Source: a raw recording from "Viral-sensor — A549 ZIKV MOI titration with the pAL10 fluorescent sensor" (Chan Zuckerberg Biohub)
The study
Live human lung adenocarcinoma A549 cells carrying a fluorescent Zika-virus sensor were filmed on a Dragonfly confocal in an uninfected control well and wells given Zika virus at MOI 0.2, 1 or 5, with 16 fields per condition. Fields of one well may overlap and are not independent replicates.

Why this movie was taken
It is one MOI 5 field in this titration, part of a viral-sensor timelapse effort; it was not chosen for what it shows. Left: GFP sensor fluorescence (white). Right: label-free phase of the same field, one plane. From general knowledge, not the record, such sensors are anchored in the endoplasmic reticulum and are designed to enter the nucleus when cut by the viral protease. There is no separate nuclear or virus marker. 100 frames, 30 min apart, 0 to 49.5 h after the first frame; time since infection is not recorded. 0.412 µm per pixel. Fluorescence is a projection that may not span the whole cell depth, with fixed contrast and gamma 0.7; bright parts can saturate. Bleaching, drift and focus are uncorrected.

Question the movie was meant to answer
Do sensor brightness and distribution, and cell shape and number, change over time at MOI 5, and if so when and in which cells?

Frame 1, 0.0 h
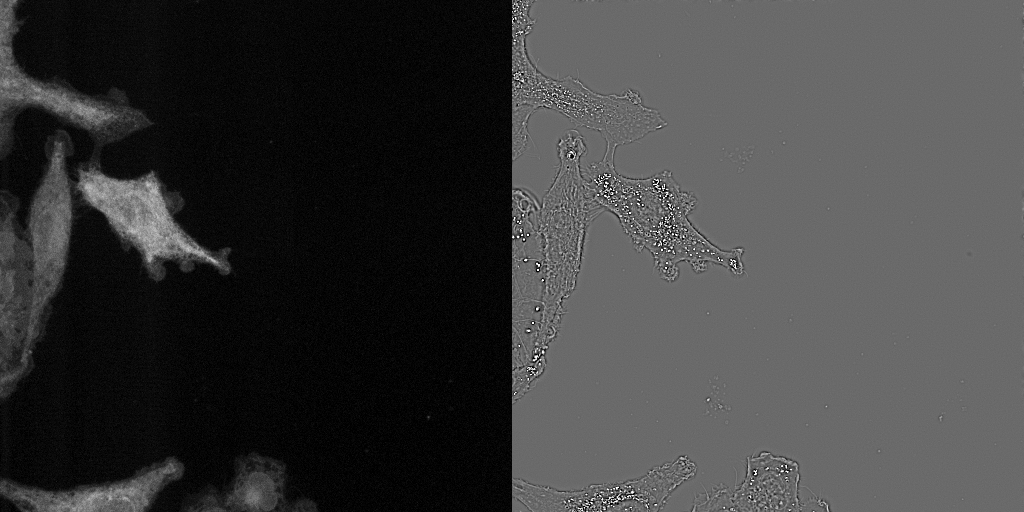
These A549 cells are epithelial cells spread flat at the edge of a sparse patch, with bare substrate beside them into which they can crawl or divide. Each makes a GFP sensor that, by its usual design, sits tethered in the endoplasmic reticulum. Zika virus enters by endocytosis, and its RNA is translated at ER membranes into a polyprotein that the NS2B-NS3 protease helps cut. The same protease should cut the sensor, freeing GFP to enter the nucleus, so the experiment asks when, and in which cells, that shift occurs and whether damage or death follows.

At this moment most cells look intact and attached. The brightest cell is stretched between several adhesion points, and a thin strand links it to its neighbour. Its sensor fills the cell body with a fine texture and leaves a slightly dimmer central oval, probably the nucleus, as expected for mostly uncut sensor. Rounded, dimmer protrusions at its margin, probably ruffles or blebs, hold less sensor, in keeping with ER-poor cell edges. The cell at the lower border differs, with a bright round centre inside dimmer cytoplasm. This could be nuclear GFP, but a thicker cell centre would look similar in projection, so infection cannot be assigned yet. Brightness differs between cells, probably through unequal expression.

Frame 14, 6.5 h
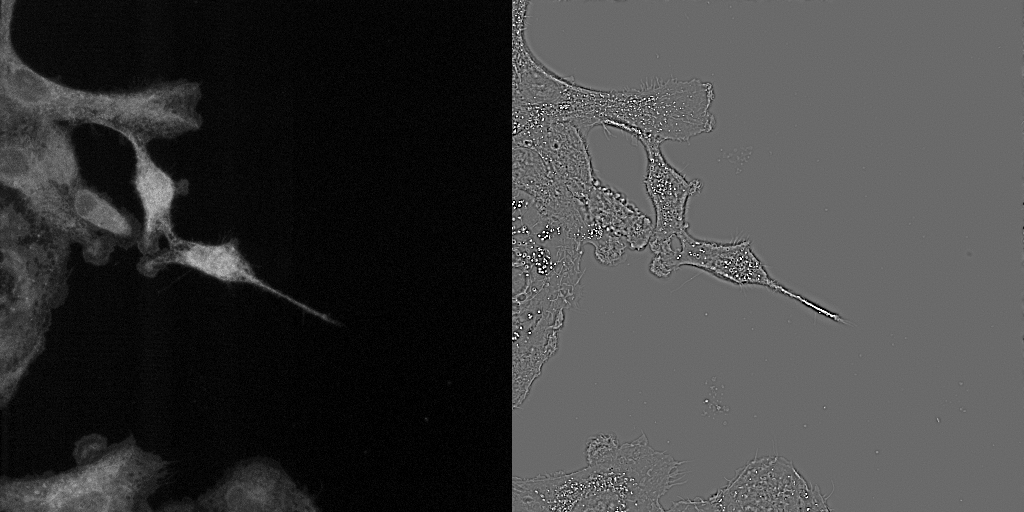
The A549 cells are still cycling and exploring the bare substrate, with no clear sign yet that viral protease has cut the sensor. The brightest cell, star-shaped with a dimmer nucleus at 3.0 h, rounds up at 3.5 h, is two round daughters by 4.0 h, and has respread as two spindles joined end to end by 4.5 h. Fine fibres left around the pair are probably retraction fibres, which hold mitotic cells to the substrate and help them respread. Both daughters carry bright sensor, as expected if the ER is shared out at division. The outer daughter reaches into open space, then its body draws back, leaving a thin, anchored process.

The dimmer neighbour divides as well: it draws in at 4.0 h, and two touching round cells take its place at 4.5 h and then respread. Division shows these cells remain viable, not that they are uninfected. The small lower-border cell lost its bright centre as it flattened, favouring thickness over nuclear GFP at the start.

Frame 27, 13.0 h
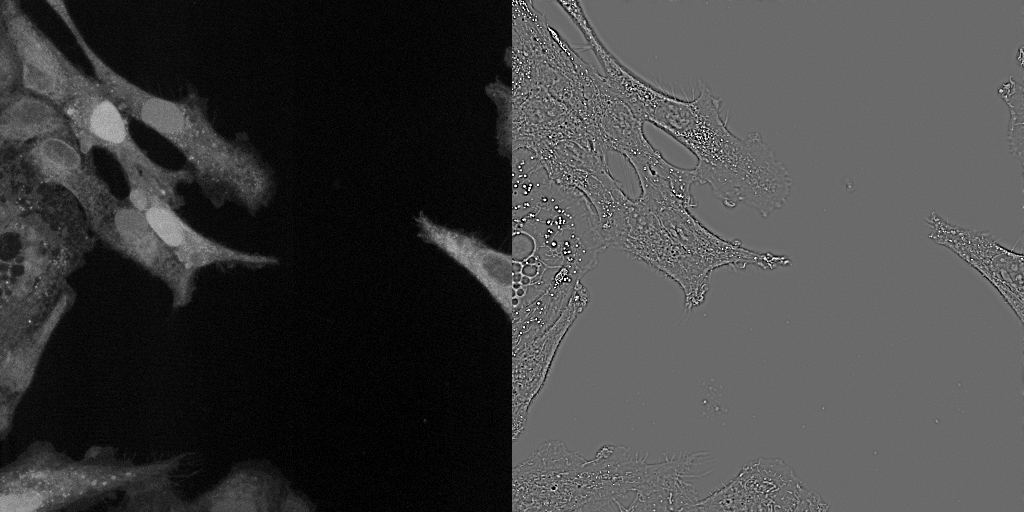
The viral protease is probably now cutting the sensor in several cells, because GFP is leaving the cytoplasm and filling their nuclei; no nucleus fills in uninfected control fields over the same hours. The long lower-border cell comes first, its nucleus outshining its cytoplasm by 10 h; the smaller cell beside it, whose bright centre faded earlier, has not changed. The two bright sisters still show rimmed nuclei little brighter than their surroundings at 10 to 11 h, then fill them by 12 h and strongly by 13 h, to nearly twice their dimming cytoplasm. The elongated upper cell follows by 13 h, and the sisters' dimmer neighbour more weakly. None of these cells rounds up in this interval, so thickness or mitotic mixing is an unlikely cause. The sisters' near-synchrony could mean that their mother was already infected.

Other cells lag: one beside the cluster keeps a rimmed, unfilled nucleus, and the newcomer across the gap keeps a dim one. The large border cell has no clear nuclear GFP. Its big vacuoles were already present within the first hour, long before any switch, so they are weak evidence of infection. The switching cells stay attached and motile, so the sensor shift precedes any visible damage in them.

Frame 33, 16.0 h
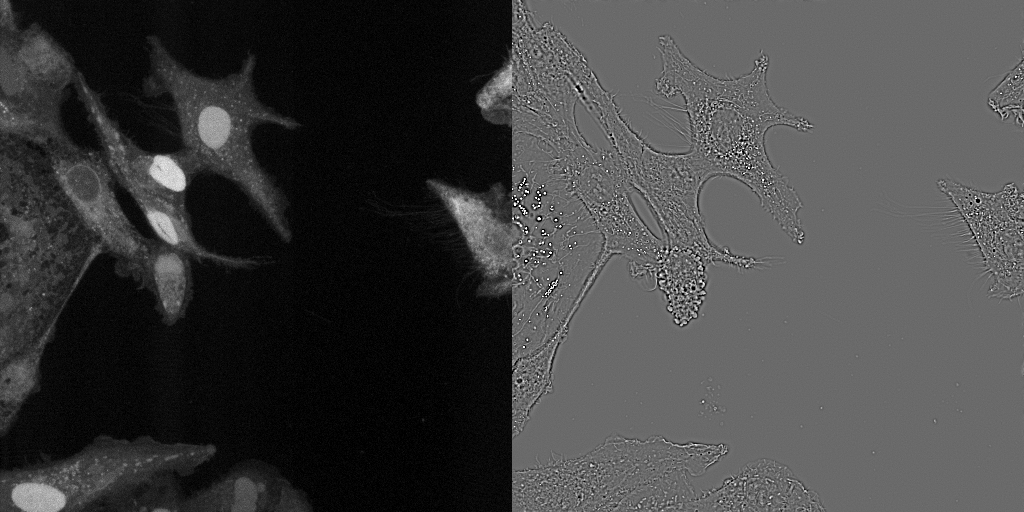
Cleaved GFP is still building up in the nuclei of cells that have already switched, so viral protease is probably still active there. The two sisters' nuclei brighten steadily as their cytoplasm dims. By 15.5 to 16 h dark creases cross them, probably folds of the nuclear envelope. The upper cell now has clear nuclear contrast, with scattered cytoplasmic puncta of unknown identity. A second cell at the lower border also shows a nucleus brighter than its cytoplasm from about 14 h, probably a later switch.

The upper cell extends new processes into open space, so GFP release has not stopped its actin-driven crawling. The sisters' dimmer neighbour instead draws in, and by 15.5 h is compact and coarsely granular in phase. This could be early virus-induced damage, but ordinary retraction or preparation for mitosis is also possible; death is not shown.

The cell beside the cluster still has a rimmed, unfilled nucleus, and the newcomer across the gap stays cytoplasmic, so switching remains cell-specific.

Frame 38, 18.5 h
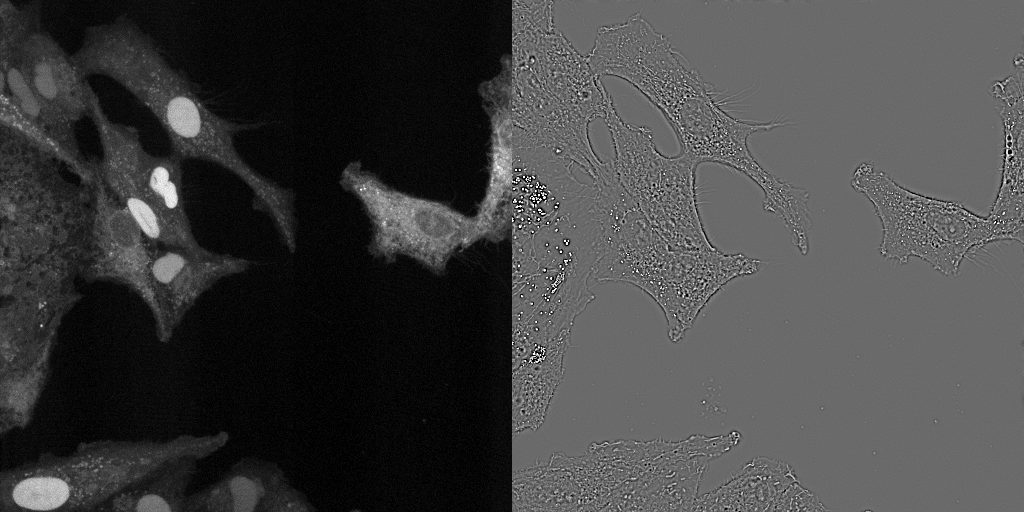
Sensor cutting is probably spreading to more cells while the switched cells stay alive and motile. In the upper-left group, two nuclei stand out above their dim cytoplasm from about 17 h, either newly switched or brought into view as the cells shift. A third lower-border nucleus also shows clear signal as it enters the field.

The sisters' compact, granular neighbour respreads from 17 h, its filled nucleus intact, so its earlier rounding was reversible retraction, not early death or division. One sister's nucleus becomes pinched into joined lobes from 17 h and stays so. In other cells Zika gathers actin, tubulin and vimentin around the nucleus (PMC10766649), which might press on it; squeezing during crawling could do the same. Apoptotic fragmentation seems less likely while that cell stays spread.

The newcomer crawls toward the cluster behind a ruffling front, its nucleus still dimmer than its bright cytoplasm. The cell beside the cluster also keeps a rimmed, unfilled nucleus, so contact with switched cells has not yet brought a visible switch.

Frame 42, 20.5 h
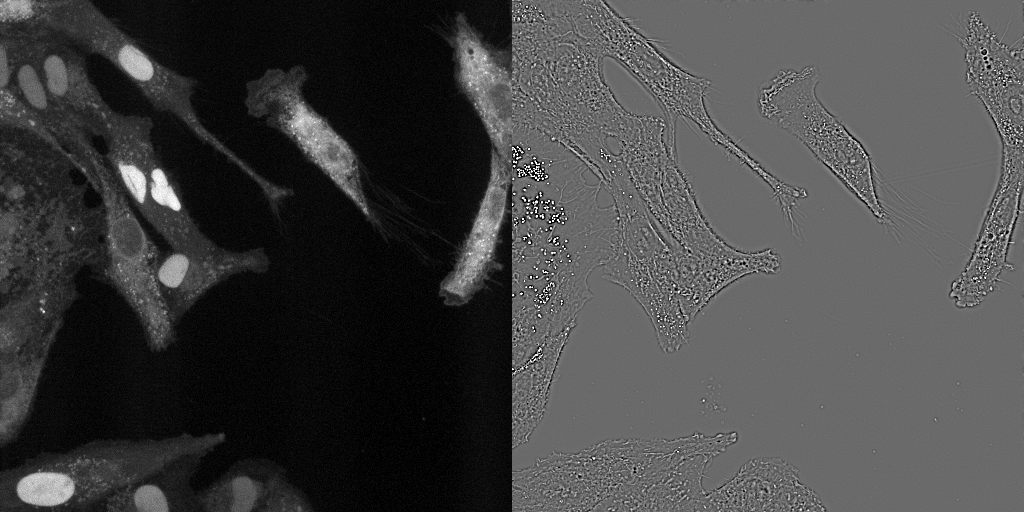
The unswitched newcomer is migrating as a lone, polarised cell, showing no sign of sensor cutting. It breaks contact with its neighbour at the far edge between 18.5 and 19.5 h, narrows, and by 20.5 h has a broad ruffled front and a tapered tail trailing retraction fibres. Probably actin polymerisation pushes the front while myosin contraction pulls the rear free of its adhesions; contact inhibition of locomotion might have helped the separation. Its nucleus stays dimmer than its cytoplasm, as do those of the two cells at that edge, so these bright cells are uninfected or have too little protease activity to show.

Switched cells remain motile too. The upper cell's body and filled nucleus draw back, leaving a long, thin process. The sisters' nuclei come close together, and the second now looks knotted as well, favouring a shared deforming force, though crowding could supply it. The cell beside them lengthens with its nucleus still unfilled, despite continued contact.

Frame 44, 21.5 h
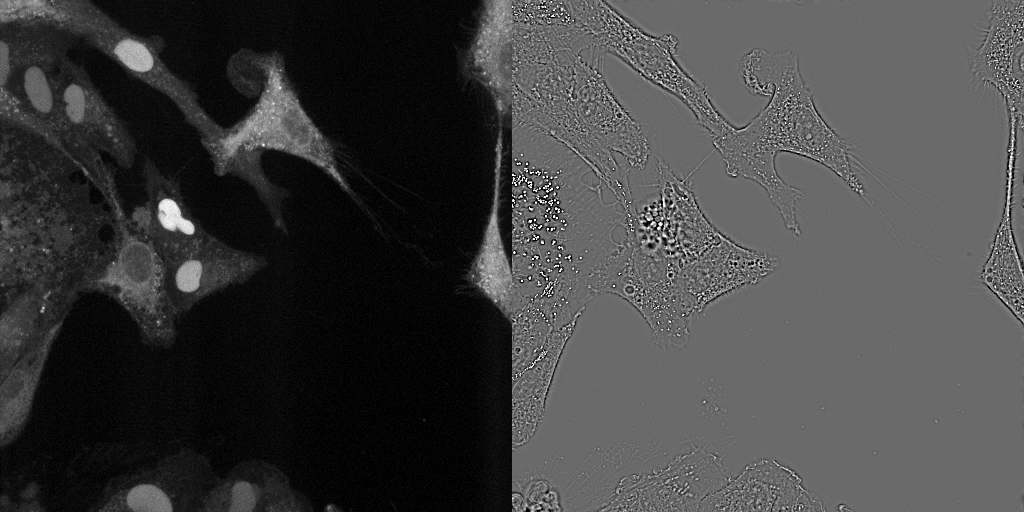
Death has now begun among cells that switched early, probably as a late consequence of infection. One bright sister loses its filled nucleus between 20.5 and 21 h, leaving a hazy spot and then a dim lump, while a coarse, bubbly mass replaces its smooth cell body in phase. Such rapid loss suggests that its membranes ruptured and soluble GFP escaped, as in lytic death, although late apoptosis is possible. The first switcher at the lower border still has a bright nucleus and a spread body at 21 h; by 21.5 h it has torn off the substrate, leaving retraction fibres, and has contracted to a bubbly body at the field edge with only dim blebs of GFP in view. The delays since their visible switches are roughly 9 and 11 h.

The other sister's more lobed nucleus stays bright, so lobing alone did not signal imminent death. The rimmed, unfilled nucleus beside it persists. The newcomer turns its protrusion onto the upper switched cell, its own nucleus still dim, while the far-edge pair stretches apart, joined by a thin strand.

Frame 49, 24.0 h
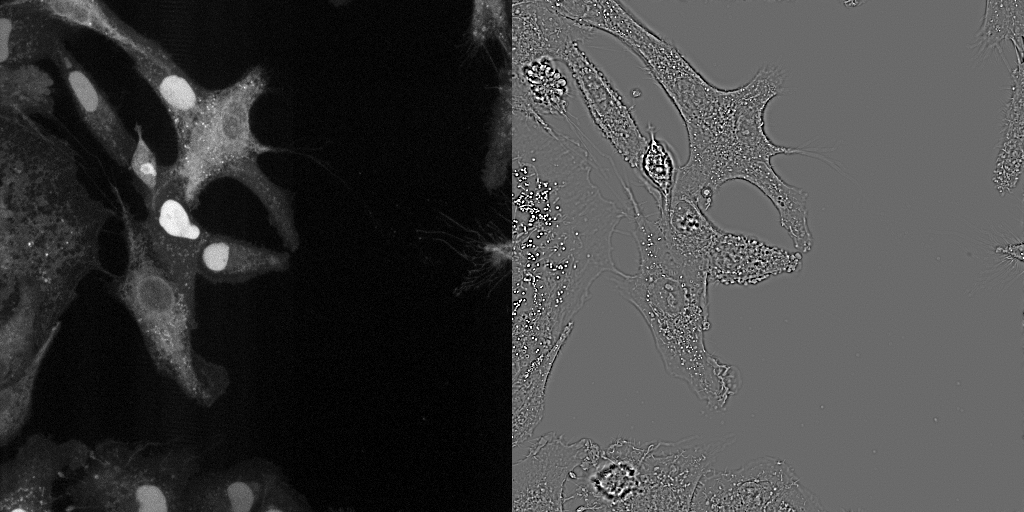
Death is spreading among cells that have switched, through a membrane-blebbing phase before their GFP is lost. At the lower border the first switcher's rounded remnant carries GFP in finger-like blebs from 22.0 to 23.0 h, fading by 24.0 h while its bubbly outline persists. That sequence suggests apoptotic blebbing, then membrane failure about 2.5 h after the cell detached. In the upper-left group one switched nucleus shrinks and dims by 23.0 h, and a bubbly ball lies there by 23.5 h; its companion narrows into a spindle but keeps a filled nucleus.

The dead sister's debris shrinks over the surviving sister, whose nucleus stays bright. A small, dense cell beside it, first seen at 23.0 h, has a bright central spot; its origin is unclear. Their granular neighbour contracts with a knobbly margin, so may be failing, yet keeps nuclear GFP.

The newcomer spreads against the upper switched cell, and it and the rimmed cell remain unswitched.

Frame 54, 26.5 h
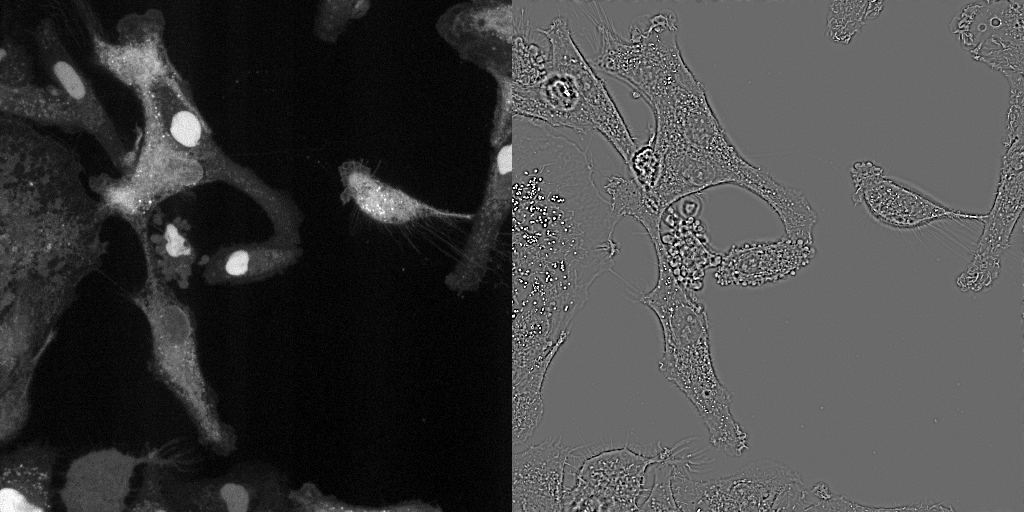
Another switched cell begins to die: the surviving sister, about 14.5 h after its visible switch. It stays smooth, with a bright nucleus, through 26.0 h, but by 26.5 h the nucleus has shrunk and become knotted, and the cell body has broken into blebs that still hold dim GFP. Blebbing and nuclear condensation while GFP is retained suggest apoptosis, probably infection-driven, though no caspase marker confirms it. Its granular neighbour develops a more knobbly margin, yet keeps nuclear GFP. The small dense cell loses its central spot by 24.5 h.

At the lower border, a switched cell with a notched nucleus at 26.0 h draws in by 26.5 h beside retraction fibres, its nuclear contrast gone and GFP evenly spread. Its smooth outline without blebs favours mitotic nuclear envelope breakdown over envelope failure in a dying cell.

The newcomer's and rimmed cell's nuclei now nearly match their cytoplasm, perhaps the start of switching, but thickening or overlap with a second bright, unswitched cell that has spread in from the upper edge could mimic it. A bright far-edge cell crawls in, trailing a tail, without clear nuclear GFP, while a filled nucleus appears behind it.

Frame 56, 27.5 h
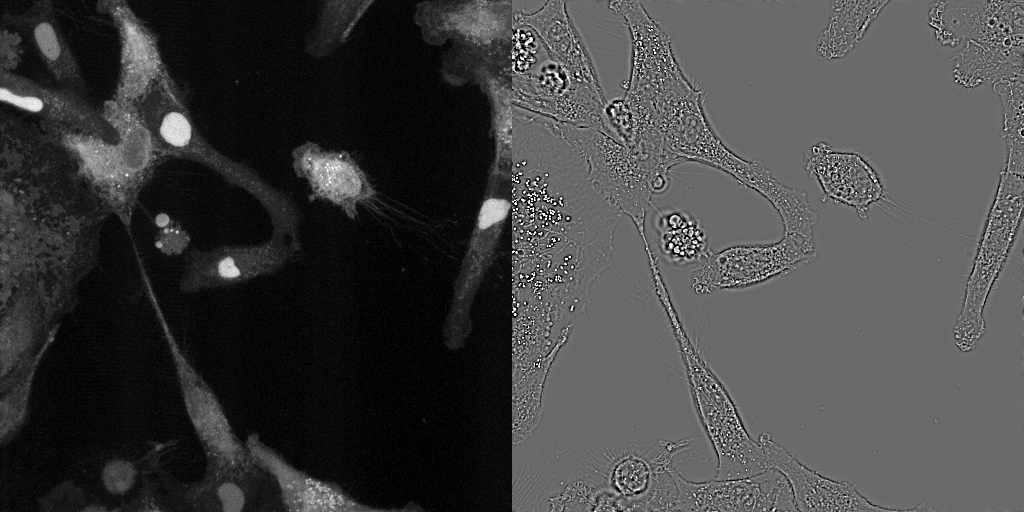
The surviving sister finishes dying in a way that fits apoptosis. By 27.0 h its knotted nucleus has given way to one bright sphere at the edge of a compact, blebbed body, and by 27.5 h the sphere has dimmed among smaller fragments. Actomyosin contraction probably packages the cell, while the dimming suggests that GFP is leaking as membranes fail.

The rounding lower-border cell is instead probably dividing. It is a smooth, evenly filled body ringed by retraction fibres at 27.0 h, and by 27.5 h a small, sharply outlined sphere and a second, out-of-focus round body lie in its place. The sphere keeps its GFP at much the same level and shows no blebbing, as expected for cytokinesis of a cell with cut sensor.

The granular neighbour smooths its margin and stays spread with a bright, notched nucleus, weakening my suggestion that it was failing. The rimmed cell crawls to the lower border on a long, thin tether without clear nuclear filling, and the newcomer's rimmed nucleus still does not outshine its cytoplasm. The far-edge crawler releases its tail and contracts into a compact body; the brightness over its centre could be thickness or early switching.

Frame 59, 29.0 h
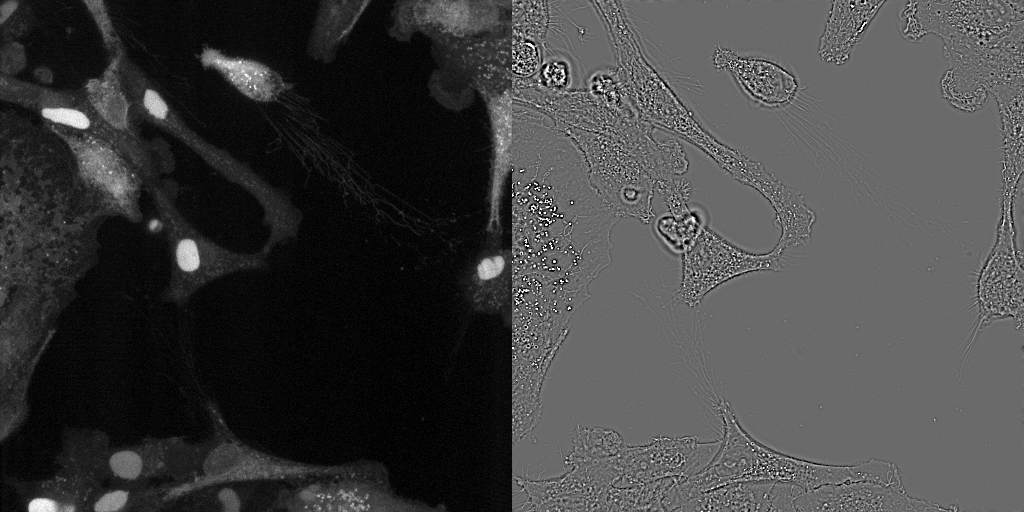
A cell with cut sensor has completed division. By 28.0 h two cells lie where the lower-border cell rounded up, the upper one spread and ruffling, each with a nucleus brighter than its cytoplasm, and both nuclei brighten further by 28.5 h. Cleaved GFP has therefore probably returned to the daughters' nuclei as their envelopes reformed, so sensor cutting had not stopped this cell's cycle. The 30 min interval and the field edge leave some doubt about the second daughter.

Other switched cells adjust their shape and contacts. The granular neighbour, with its nucleus filled since about 13 h, broadens into a triangle and, by 29.0 h, reaches back toward the cluster, while its notched nucleus relaxes into a smooth oval. That deformation was therefore reversible, probably set by cytoskeletal tension. Beside it, the dead sister's remnant condenses, with only a small bright spot of GFP in the imaged depth; engulfment by the neighbour is possible but not shown.

The rimmed cell's tether detaches between 28.0 and 28.5 h, leaving fibres as it spreads along the border. Its nucleus and the newcomer's remain unfilled. The far-edge crawler pushes a ruffled front forward, then releases its tail by 29.0 h; without clear nuclear filling as it elongates, its earlier central brightness was probably thickness.

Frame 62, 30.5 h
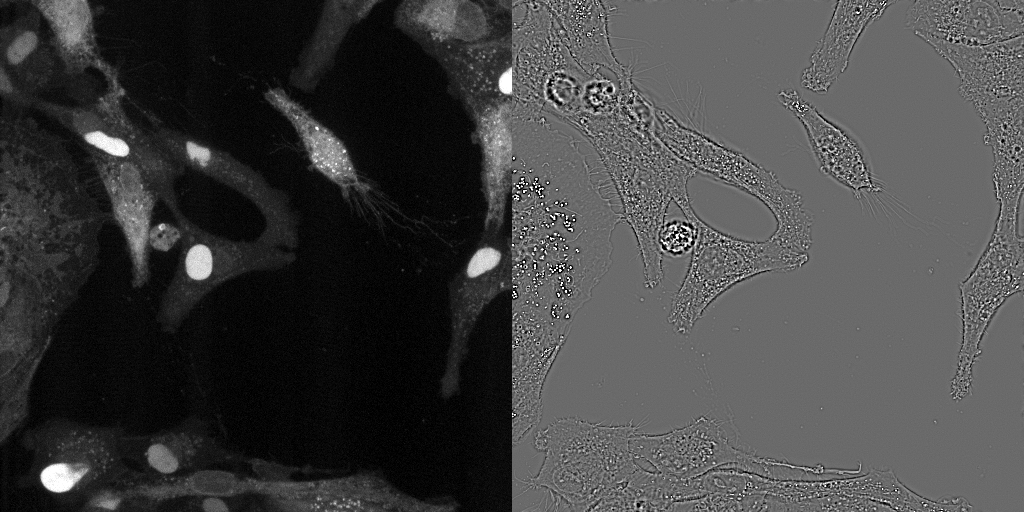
The unswitched crawler is repolarising repeatedly instead of migrating persistently. It spreads at 29.5 h, moves back along the retraction fibres it left earlier with a ruffled front at 30.0 h, then elongates the other way by 30.5 h. Adhesive tracks may guide it, but its nucleus still does not clearly fill. The newcomer extends along the cluster while its rimmed, unfilled nucleus slides into that extension, so contact with switched cells still brings no visible switch.

Switched cells also remain active: the far-edge one pushes out a long process and its nucleus smooths. The upper one stays spread, but its nucleus becomes deeply notched by 30.5 h; similar notching relaxed in its neighbour, so this need not mean death.

The dead sister's remnant rounds into a vacuolated body with dim GFP throughout and bright fragments that shrink, so part of its membrane is still sealed. Swelling or merging debris could explain the shape; engulfment remains unproved.

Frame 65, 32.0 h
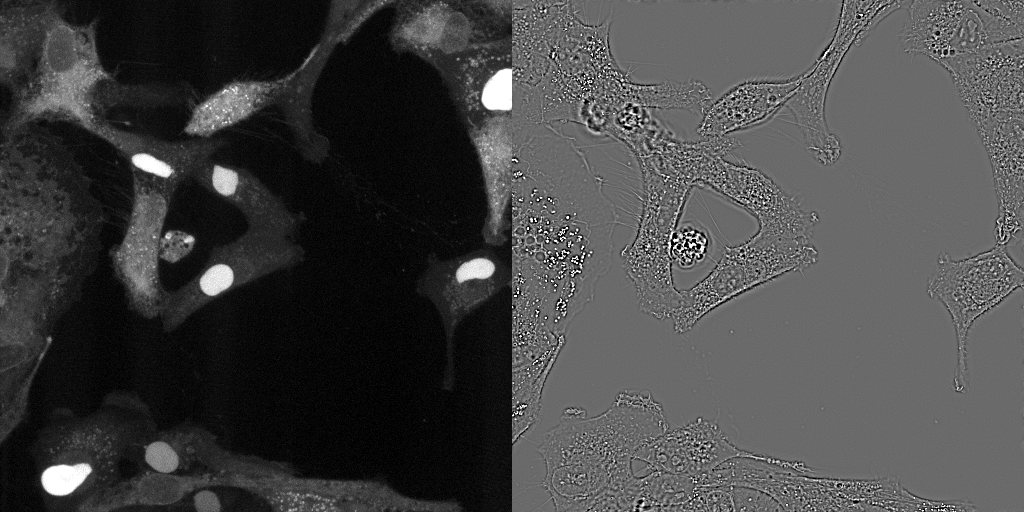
The surviving cells keep exploring and remaking contacts, with no new death and no clear new switch. The unswitched crawler sends a ruffled front toward the cluster by 31.0 h, frees its trailing fibres after 31.5 h and narrows into a spindle whose rear strand runs along a dim cell. That dim cell extends into the space it left. Bright puncta stand out in the crawler's cytoplasm, perhaps ER clusters or vesicles, but its nucleus does not fill. The newcomer broadens beneath the cluster behind new ruffles, its nucleus also unfilled. A bright cell spreading into view at the upper left likewise has a nucleus dimmer than its cytoplasm.

The upper switched cell's notched nucleus rounds out by 32.0 h, a second example of reversible deformation. The far-edge switched cell instead draws in its long process and its nucleus gains a notch, which fits changing cytoskeletal tension.

The dead sister's vacuolated remnant keeps its GFP and bright fragments against the newcomer's edge, so its clearance is slow and engulfment remains unshown.

